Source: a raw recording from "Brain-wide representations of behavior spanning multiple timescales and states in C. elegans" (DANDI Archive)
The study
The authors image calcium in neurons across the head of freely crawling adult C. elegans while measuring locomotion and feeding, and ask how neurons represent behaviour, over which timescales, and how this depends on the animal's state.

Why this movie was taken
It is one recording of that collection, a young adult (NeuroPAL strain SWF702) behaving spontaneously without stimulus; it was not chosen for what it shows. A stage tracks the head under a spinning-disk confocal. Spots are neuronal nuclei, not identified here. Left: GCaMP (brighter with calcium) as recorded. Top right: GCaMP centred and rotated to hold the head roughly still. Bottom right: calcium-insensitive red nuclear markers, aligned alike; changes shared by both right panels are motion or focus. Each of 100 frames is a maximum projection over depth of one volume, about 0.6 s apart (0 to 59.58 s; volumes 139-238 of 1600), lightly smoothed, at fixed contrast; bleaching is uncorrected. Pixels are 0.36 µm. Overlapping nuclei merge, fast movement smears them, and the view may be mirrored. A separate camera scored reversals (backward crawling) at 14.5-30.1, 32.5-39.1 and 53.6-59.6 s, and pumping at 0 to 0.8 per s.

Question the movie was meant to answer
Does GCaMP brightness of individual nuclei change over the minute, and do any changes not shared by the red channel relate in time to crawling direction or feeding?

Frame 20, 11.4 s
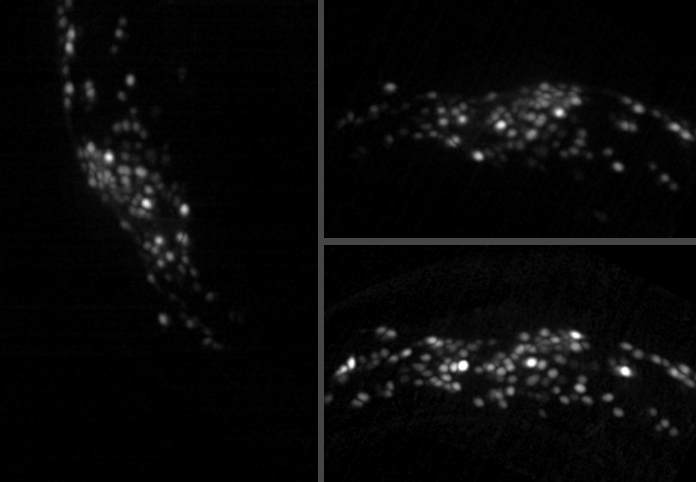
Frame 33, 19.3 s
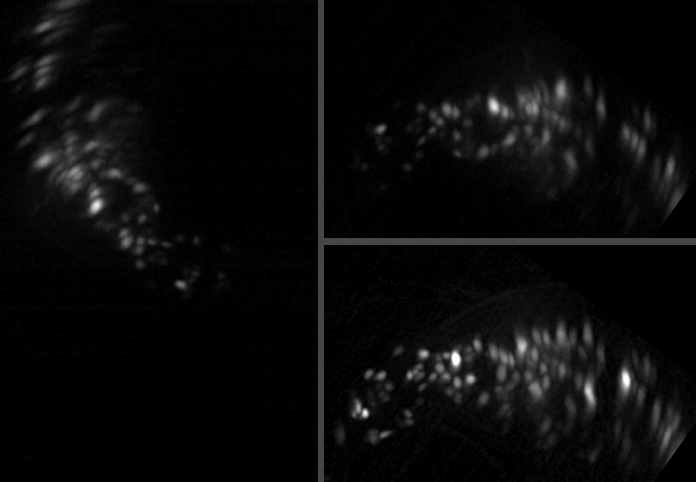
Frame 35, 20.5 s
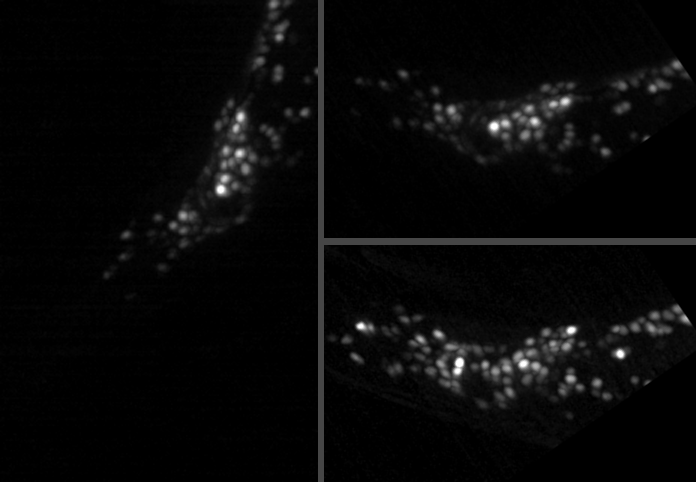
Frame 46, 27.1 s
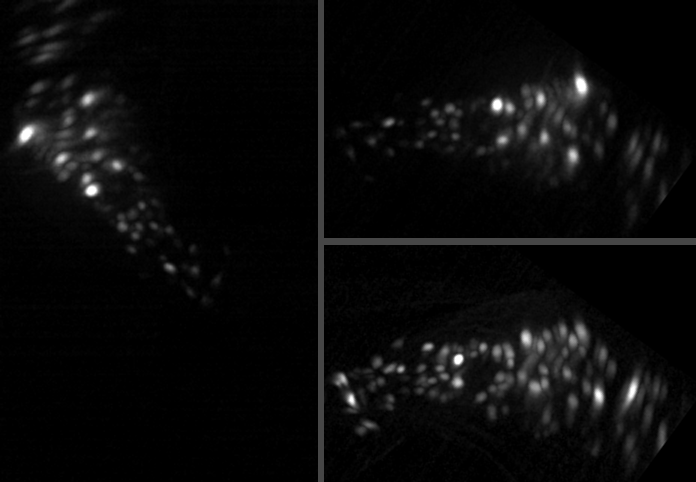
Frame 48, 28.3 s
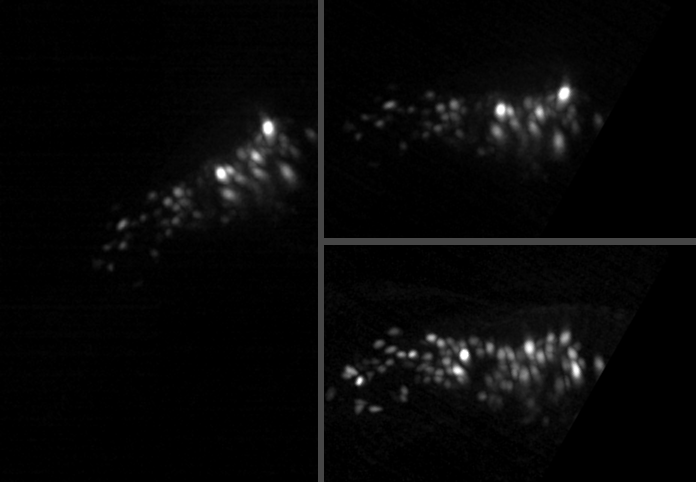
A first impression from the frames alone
Two neighbouring neurons exchange calcium with crawling direction, but with unequal kinetics and a period when both are high. Seen: the rear cell is high before 14.5 s, loses about half its GCaMP within 2-4 s of reversal onset, returns at about 45 s and falls again around 53.6 s. The tip cell fades until 15 s, climbs for about 10 s through the first reversal, fades over about 10 s from 43 to 54 s, then climbs again. Red markers do not match these changes. Around 45-47.5 s both are bright, so this is not a strict either/or switch. Known: reversal interneurons such as AVA rise during reversals and decay slowly. Inference: the rear cell may be switched off quickly by reversal onset, while its return waits for a slowly clearing reversal signal. The overlap could also be residual calcium in the tip cell.

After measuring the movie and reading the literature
Neighbouring forward and backward neurons take turns
In one crawling worm, one nerve cell's calcium fell fast at both reversals it entered bright, while a neighbour's rose over about ten seconds during the long first one; they resemble known forward- and reverse-active neurons, but neither cell was identified and the cause was not tested.

First, what is missing. Neither nucleus was identified, 3D traces were not available, marking was not blind, and no inhibition or cause was tested. The positive control for the automatic method failed in this movie. The claim therefore concerns two cells in one minute of one worm, with partial repeats.

Two neighbouring nuclei at the rear of the head ganglion change calcium in opposite directions. I followed them with red-channel flow and manual correction and read their traces. The weakly red rear cell falls at 2 of 2 reversals it enters bright, roughly halving in about 2.5 s at the first and faster at the second. It is mostly dim through the first two reversals and the pause between them, with some brighter frames. It returns at about 45 s, some 6 s after the second reversal ends. The tip cell rises for at least 10 s in the one reversal where this can be measured, then clips, fades from 43 to 54 s and partly recovers. Both are bright at about 44.5-47 s and, less certainly, at 3-5 s.

The red channel is not silent. Rear green and rear red correlate at +0.57, and tip red rises and falls with tip green. The ratio still changes about 3-5 fold in the rear cell and about 2 fold in the tip, so I keep the exchange but not its exact amplitudes. Maximum projection can merge nuclei and let the tip's halo into the dim rear cell; clipping hides the tip's peak; smearing affects several transitions. These could distort timing and amplitude. They are unlikely to create the whole exchange.

A similar pair appears in 1 of 5 movies opened, 16049378. A similar forward cell appears in 2 of 5, adding 16049393, where it returned about 2-3 s after the reversal, as running resumed. One movie was unclear and two were only viewed. I chose these matches after seeing the traces.

The likely reading is ordinary forward- and reversal-active neurons with different kinetics. A slowly clearing reversal signal is one possible reason for the late return, but the worm was also slow to resume running, and only one delayed return was seen. The tip cell as sole off-switch is doubtful: at the second fall it was itself still falling, although at the first it had already begun a slight rise.

The nearest paper I opened, PMC13246447, already describes forward-active AVB, RIB and RID and varied forward-cell dynamics. What is left is one-animal timing. The source paper could not be read. Labelled 3D traces in the archive, averaged over all reversals and aligned to run onset, would settle it.

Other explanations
1. Return delay follows the worm's delayed resumption of running. For: after 39.1 s velocity was about 0.04, 0.02, 0.00 mm/s, whereas in 16049393 the return accompanied running at 0.08 mm/s. Against: the rear cell rose while net velocity was still zero. 0.4; n = 1 delay each, untested.

2. Overlap is residual calcium or slow indicator in the tip cell. For: tip already falling at both overlaps. The fits (7.6 +/- 1.3 s; 11.7 +/- 6.9 s, the latter poorly constrained) do not separate activity from indicator. 0.4, untested.

3. Tracking, merging or halo. For: many smeared frames, manual corrections, rear red correlated +0.57 with rear G, tip red moving with tip G. Against: G/R changes of about 3-5 fold in the rear cell and about 2 fold in the tip, visible bright round rear cell in frames 75-90 and 10-25. 0.1 for the exchange as a whole; 0.35 for its fine timing and for the tip's changes at the third reversal.

4. Focus, motion or bleaching alone. The changes are opposite in neighbours and reversible, but red is partly shared, so some of the amplitude is of this kind. 0.05 as the whole explanation.

5. Direct inhibition of the rear cell by the tip cell. Mixed: at the second fall the tip was itself still falling (against); at the first the tip was already rising slightly, 385 to 546 over 14.4-16.9 s, with red also up. My earlier statement that the rear always falls before the tip rises is withdrawn. 0.15, untested.

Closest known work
Nearest paper opened: PMC13246447 (passages). Same: whole-brain imaging in moving worms; AVB, RIB and RID activate as forward movement begins and stay high in runs; forward-active neurons have varied dynamics. Differs: named classes, 54-272 runs. Left as new here: only the one-animal timing of an unnamed pair.

PMC7014571 (passages opened): long-timescale forward/reverse command activity, with AVA and AVB controlling motor neurons. Differs: not this pair's kinetics.

PMC7338056 (abstract only): feedforward excitation and mutual inhibition between motor-state neurons. Differs: escape responses.

PMC8439659 (abstract only): AVAL/AVAR transients in backward locomotion.

PMC12768384 (abstract only): model of premotor forward/reversal dynamics.

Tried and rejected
- Automatic ranking of forward-on and reversal-on cells, as a positive control on the main movie: failed to list either cell. It used fewer links and a sparse blob list. Its null in 16049388 (only weak forward-on candidates, e.g. G 518/367, red 175) is uninformative, and its positives need caution.
- Single-seed flow for the tip before 17 s: slipped; manual positions used.
- 16049378: the pale-red cell's track also gave isolated high values during reversal (677 near 54-55 s, red raised there to 320; 596 near 42 s from the other hub). Other cells were more strongly forward-on, so the pale-red match was a choice.
- 16049393: the forward cell also dipped near 38 s during forward crawling (367 and 255 from two hubs); none of the nearest cells gave a clear slow reversal rise.
- Tip peak, plateau and second-reversal rise: not measurable, clipped. The fitted tip midpoint (21.0 s) uses a clipped trace, and its main step (461 to 941 over 18.7-20.5 s) spans smeared frames with red also rising (371 to 624).
- Within-cell tip G against red correlation: not computed.

